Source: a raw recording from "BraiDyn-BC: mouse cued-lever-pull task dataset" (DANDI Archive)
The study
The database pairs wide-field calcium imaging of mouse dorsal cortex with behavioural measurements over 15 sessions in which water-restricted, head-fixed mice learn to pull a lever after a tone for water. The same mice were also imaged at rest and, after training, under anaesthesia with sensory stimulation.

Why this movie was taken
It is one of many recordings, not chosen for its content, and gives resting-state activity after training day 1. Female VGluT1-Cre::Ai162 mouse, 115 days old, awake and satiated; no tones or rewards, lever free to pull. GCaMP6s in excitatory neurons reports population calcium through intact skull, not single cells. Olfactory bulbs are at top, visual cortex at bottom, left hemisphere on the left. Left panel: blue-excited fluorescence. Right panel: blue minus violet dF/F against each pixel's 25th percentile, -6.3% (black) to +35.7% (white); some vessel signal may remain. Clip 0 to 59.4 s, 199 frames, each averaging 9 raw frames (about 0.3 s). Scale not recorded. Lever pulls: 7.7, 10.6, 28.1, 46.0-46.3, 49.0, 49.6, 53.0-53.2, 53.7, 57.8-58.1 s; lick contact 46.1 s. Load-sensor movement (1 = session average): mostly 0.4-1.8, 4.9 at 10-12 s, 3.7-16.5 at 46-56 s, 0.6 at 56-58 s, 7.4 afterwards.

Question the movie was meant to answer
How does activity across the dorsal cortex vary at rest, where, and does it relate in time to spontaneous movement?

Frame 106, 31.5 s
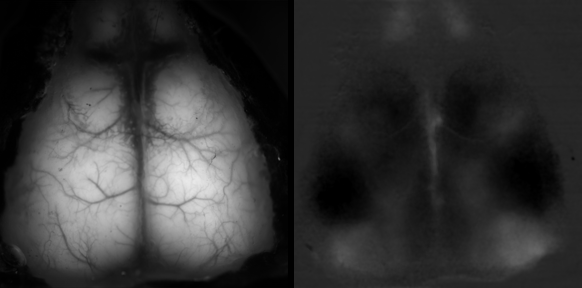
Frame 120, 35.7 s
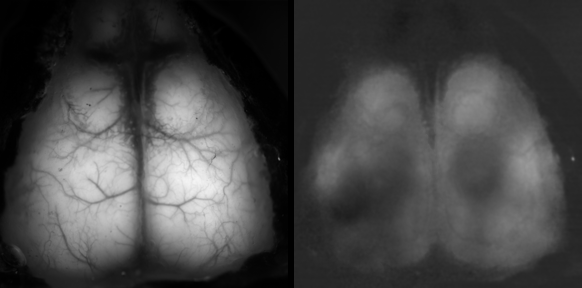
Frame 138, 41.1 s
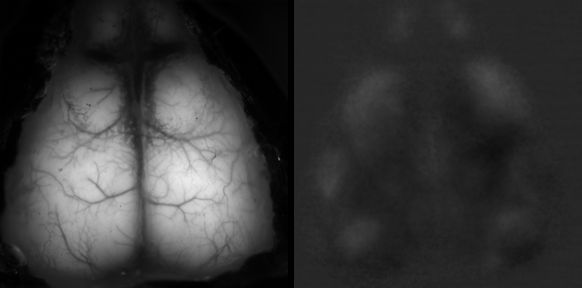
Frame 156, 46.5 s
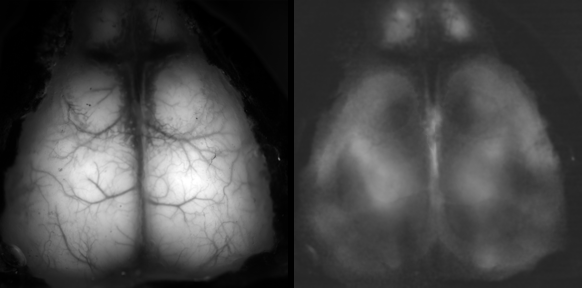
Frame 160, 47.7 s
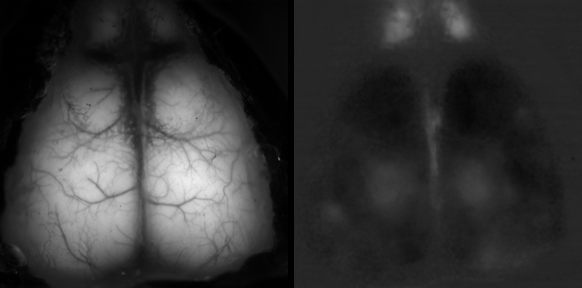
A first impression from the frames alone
One-sided visual calcium event that rises and halves within about 0.3 s steps. My frame-by-frame notes record right visual cortex jumping from about 10 to 32% in one averaged frame (38.1 s), equally in uncorrected fluorescence, then halving by 38.4 s while the left stays low. The sheets here show only its flanks: a right visual lead at 37.2 s and none left at 39.0 s. The opening event also drops faster than GCaMP6s usually decays. Such a size, speed and one-sidedness imply very synchronous firing that stops abruptly, or a non-calcium contribution to the decay. One possibility is a left-eye visual transient. Another is a brief hypersynchronous, interictal-like discharge, as reported in some broadly expressing GCaMP6 mouse lines; whether this line does so here is unknown. This matters because a few such events could dominate resting correlations.

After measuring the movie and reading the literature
A brief one-sided burst in right visual cortex
Once in a minute of rest in the dark, one mouse's right visual cortex brightened by about 23 percentage points within a third of a second and faded over the next second, while the left visual cortex barely joined in; what caused it is not known.

What cannot be tested comes first: raw 30 Hz frames, electrical recording, left-eye video and the rest of the session were unavailable, so cause is open. This is one event in one mouse.

A mouse at rest in the dark showed one very large, very short activation of right visual cortex at 38.1 s. The first reader's numbers hold: corrected signal at the focus goes 10.7, 33.8, 18.6, 8.3% in successive 0.3 s frames, and uncorrected blue 8.9, 31.4, 16.2, 4.2%. The left mirror site rises only from 3.0 to 7.9% and falls back.

It is not optical. Registration shift is at most 0.08 px, blue is unsaturated, the dark corner is flat and no frame is duplicated. Violet does not rise; it dips locally 0.9 s later, which I read as a vascular response to local firing. Averaging nine frames cannot make the jump, only blunt it and hide its true rise time.

Is the fall too fast for calcium? Not by this dataset's standard: the next frame retains 0.57 of the peak, and six other large brief events retain 0.44-0.66. Those six could share an unusual cause, and the same mouse under anaesthesia shows no large peak narrower than 0.91 s. Brief synchronous firing is supported; a non-calcium contribution is not needed.

Is it a separate class? In this clip it is the only peak above 20% and narrower than 0.9 s, limits chosen after the fact. Its right-left difference is 23 points, and 0 of 5 other movies exceed 10. Large brief peaks of some kind occur at 12 frames in 3 of 5 movies; the 7 I viewed were bilateral. Several resemble in form the aberrant events of other GCaMP6 lines (PMC5604087), but without electrical recording that is not shown, and the visual event differs in place and laterality.

I weakly favour an extreme spontaneous or left-eye-related burst of right V1. Its lateralised map resembles the same mouse's left-eye flash response (r = 0.86), though small steps elsewhere reach 0.85, so this names the area only. Right visual cortex already led for over two seconds, and the clip opens with a related right-dominant pattern. Against this, the event is isolated in size and width, and darkness argues against visual input. A focal interictal-like discharge remains a serious rival.

The source passages read do not report such events. Recordings were in darkness and only the right eye was filmed, so the suggested eye-video check cannot see the left eye. Effect on left-right visual correlation is small: 0.88 with the event, 0.91 without.

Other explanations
1. Focal interictal-like hypersynchronous event, about 35-40%. For: isolated size-width point, stationary focus, faint mirror-site spot, right-below-left afterwards, large brief events in two other mice of this genotype. Against: n = 1 in 60 s; the published GCaMP6-line events are nearly always bilaterally symmetric, frontal-lateral and at about 0.1-0.5 Hz; right lead beforehand and the opening event link it to graded activity. The deciding test, LFP, cannot be run.

2. Transient through the left eye (stray light, blink, eye movement); part of the favoured explanation, about 15%. For: correct area. Against: darkness, light shield, infrared cameras. Only the RIGHT eye was filmed, so the proposed eye-video check cannot see the left eye.

3. Light leak, image shift or splice, <3%. One oddity: a thin rim below right visual cortex also brightens, at the dim brain edge; I take it as scattered light from the event, untested.

4. Haemodynamic or correction artefact producing the fast decay, <5%: blue and corrected both halve in one frame while violet changes by 0.1 point. Haemodynamics may contribute to the later undershoot in blue, where violet moves by about 2 points.

5. Averaging or excerpting. Averaging 9 raw frames cannot create a 23-point rise; it can only lower and widen a shorter peak, and it hides the rise time and whether there was one discharge or several. The 25th-percentile baseline of this 60 s excerpt sets absolute percentages, not the one-frame jump. The excerpt makes rate and uniqueness unknowable.

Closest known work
Nearest opened: PMC5604087, aberrant large brief events in GCaMP6 lines. Same: very large, brief, widefield, prominence-width outlier, occasionally in visual cortex. Differs: nearly always bilateral, frontal-lateral, repeated; Ai162 is absent from its incidence table; Slc17a7;Camk2a-tTA;Ai93 positive in 1/5 mice, Slc17a7;Ai95 in 0/7. Left as new: one single unilateral visual event in one VGluT1-Cre;Ai162 mouse, cause unproven.

PMC6510533 (opened): ongoing activity largely bilateral, less so in monocular V1. Differs: statistical; no single giant event in the passages read.

PMC5550430 (opened): picrotoxin V1 focus, interictal events of median 0.5 s, standing and homotopic. Differs: drug-induced, about 13 per minute, imaged over one hemisphere, homotopic sites in higher areas.

PMC5223162 (abstract only): induced focal V1 interictal spikes, anaesthetised, that need not invade the other hemisphere.

PMC9534749 (abstract only): saccade-related V1 input with a pulvinar component; possible driver, untested.

PMC8060029 (opened): GCaMP6 kinetics; no decay value extracted.

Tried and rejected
Light change, image shift, duplicated frames, blue saturation and a vascular cause of the decay were tested and rejected. "Decay too fast for calcium" is not supported: six other large brief events fall as fast; but no published GCaMP6s decay value was extracted, so this is a within-dataset comparison, and those six could share an unusual cause. The anaesthetised flash was dropped as a kinetic benchmark: responses are slow and no big peak there is narrower than 0.91 s, which by itself goes against "ordinary decay". Domination of resting correlation is not supported: removing frames 127-131 moves left-right visual correlation from 0.88 to 0.91, although frames 128-130 hold 26% of R-L variance. Two scripts gave no result (a check printed nothing, a check failed) and were redone as checks.

